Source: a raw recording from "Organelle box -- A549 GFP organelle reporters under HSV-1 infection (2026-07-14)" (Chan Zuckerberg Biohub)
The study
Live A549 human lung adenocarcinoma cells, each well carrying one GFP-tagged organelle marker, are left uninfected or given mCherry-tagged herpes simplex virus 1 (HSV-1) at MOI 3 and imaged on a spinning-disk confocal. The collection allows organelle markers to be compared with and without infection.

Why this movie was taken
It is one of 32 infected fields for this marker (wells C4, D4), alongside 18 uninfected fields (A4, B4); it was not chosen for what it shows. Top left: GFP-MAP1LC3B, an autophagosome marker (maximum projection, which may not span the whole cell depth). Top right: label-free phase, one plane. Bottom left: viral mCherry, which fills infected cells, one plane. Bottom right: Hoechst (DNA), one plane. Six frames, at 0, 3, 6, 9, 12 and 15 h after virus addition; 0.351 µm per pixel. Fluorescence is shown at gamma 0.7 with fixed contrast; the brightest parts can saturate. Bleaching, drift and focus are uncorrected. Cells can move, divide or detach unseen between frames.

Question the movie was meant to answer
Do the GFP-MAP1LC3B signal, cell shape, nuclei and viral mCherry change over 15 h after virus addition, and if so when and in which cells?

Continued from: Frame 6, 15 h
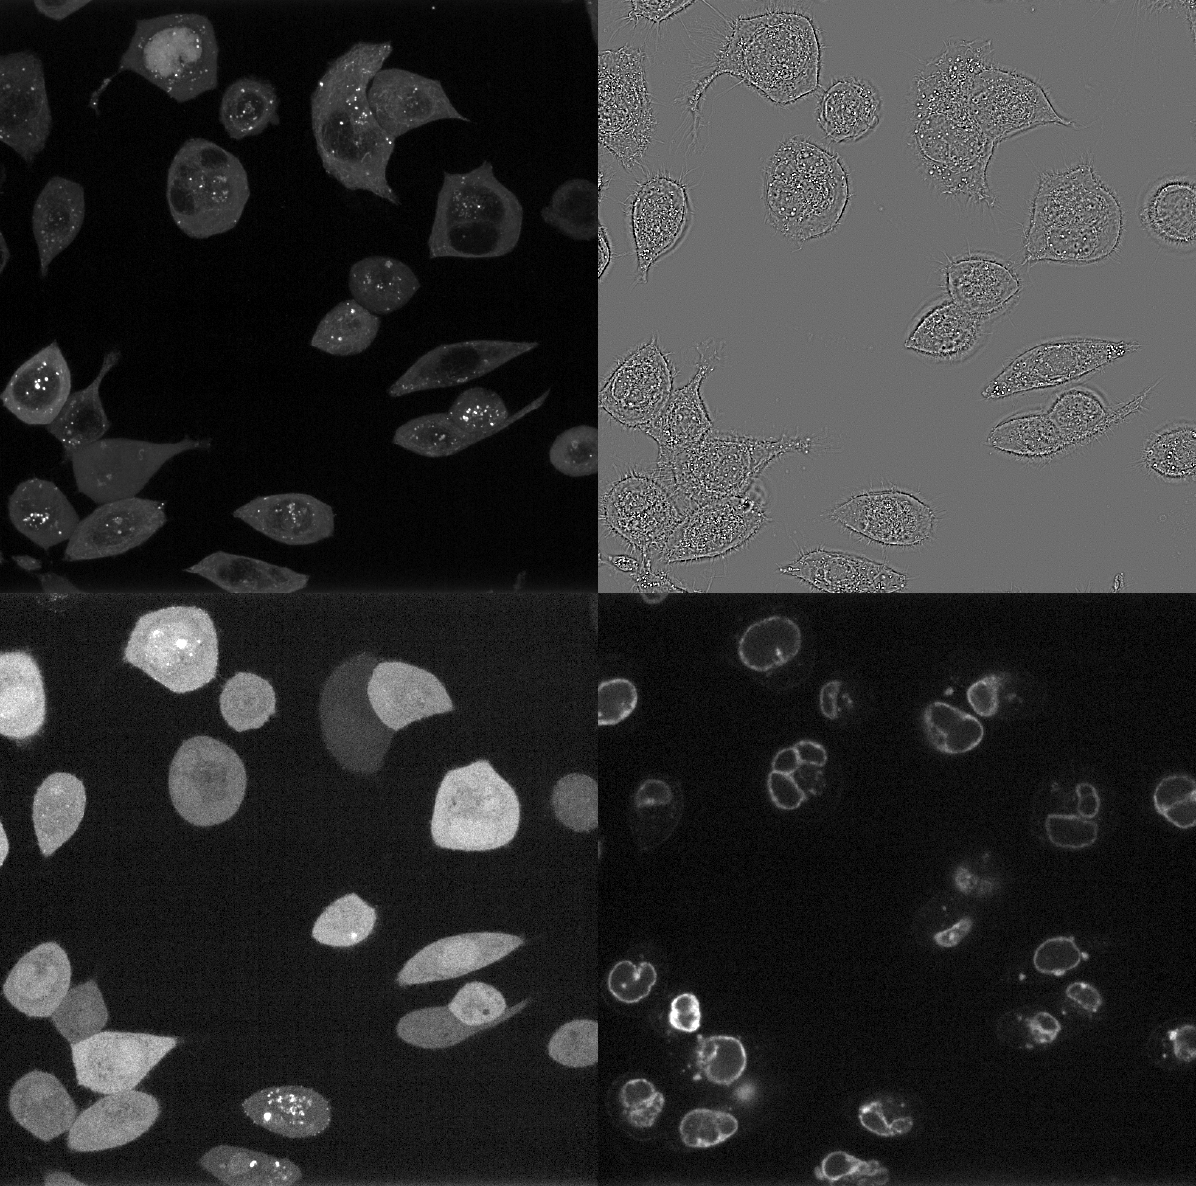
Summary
HSV-1 delivers its genome to the nucleus, expresses its genes there and builds replication compartments that displace host chromatin. LC3 puncta meanwhile report the balance between autophagosome formation and clearance. At 0 h the cells already varied in puncta, nuclear shape and attachment. By 3 h many had retracted or rounded without clear mCherry. Retraction continued to 6 h, when cells covered about 24% of the field instead of 43%, and by 9 h several had re-spread. Three uninfected fields instead spread or stayed spread, and mitotic figures appeared in them.

Viral mCherry appeared in some cells by 6 h, in most by 9 h and in almost all by 12 h, and it was still rising in late starters at 15 h. Variable dose or entry time probably explains this stagger. Hollow, Hoechst-rimmed nuclei rose from none at 0 h to about a quarter of measurable nuclei at 6 h and half at 12-15 h, against at most 4% in uninfected fields, as expected of replication compartments. Some nuclei cleared before mCherry was visible. LC3 puncta rose in some cells and fell in others. At 15 h one cell had LC3 concentrated over its nucleus. Dark, LC3-poor nuclei are normal, being common at 0 h and in uninfected cells. Most infected cells stayed attached.

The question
Yes for mCherry, nuclei and shape; no clear viral effect for LC3. Viral mCherry is at most a trace at 3 h, patchy at 6 h, then nearly universal by 12 h, with one clearly negative cell at 15 h. Nuclear clearing follows from 6 h and recurs in infected fields of both wells but not in three uninfected fields. Cell shape changes earliest, by 3 h in two fields of this well and by 6 h in a field of the other infected well. It is associated with infection, but it is reversible and does not track mCherry cell by cell; a handling effect of the inoculum is not excluded. LC3 puncta per cell area fell in infected and uninfected fields alike, so that decline is not evidence of viral suppression. Diffuse LC3 also weakened in both, which suggests bleaching, though this field fell more than the controls measured; host shutoff could add to it. Three-hour gaps leave onset times and some cell identities uncertain, and fields within a well are not independent replicates.

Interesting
1. The upper-left infected cell has LC3 concentrated over its nucleus by 15 h, mainly because cytoplasmic LC3 fell. I am fairly sure of the contrast but unsure of its cause, because a projection also includes cytoplasm above the nucleus. I saw no equally clear case in two other infected fields. Confocal stacks, a lipidation-defective LC3 and a free nuclear-envelope leak reporter would test it.

2. Bright mCherry foci lie within the Hoechst outlines of a few cells from 6 h. In the lower-central cell they multiply from 9 to 15 h, but by 15 h many of the small ones sit beside or between the nuclear lobes, outside the outline in that plane. They could be viral assemblies or tagged-protein aggregates, and those outside could be lysosomal cargo. Co-staining for ICP8, capsid protein and LAMP1 would help.

3. The upper cell of the central pair stays mCherry-negative through 15 h beside a bright neighbour, yet its nucleus looked rimmed and cleared at 6-12 h. The crescent's nucleus likewise cleared at 9 h, before its mCherry was visible. Infection with a late or weak reporter therefore looks likelier than escape from entry, although out-of-focus Hoechst leaves doubt. Viral-genome FISH with ICP4 staining, plus longer imaging, would separate these.

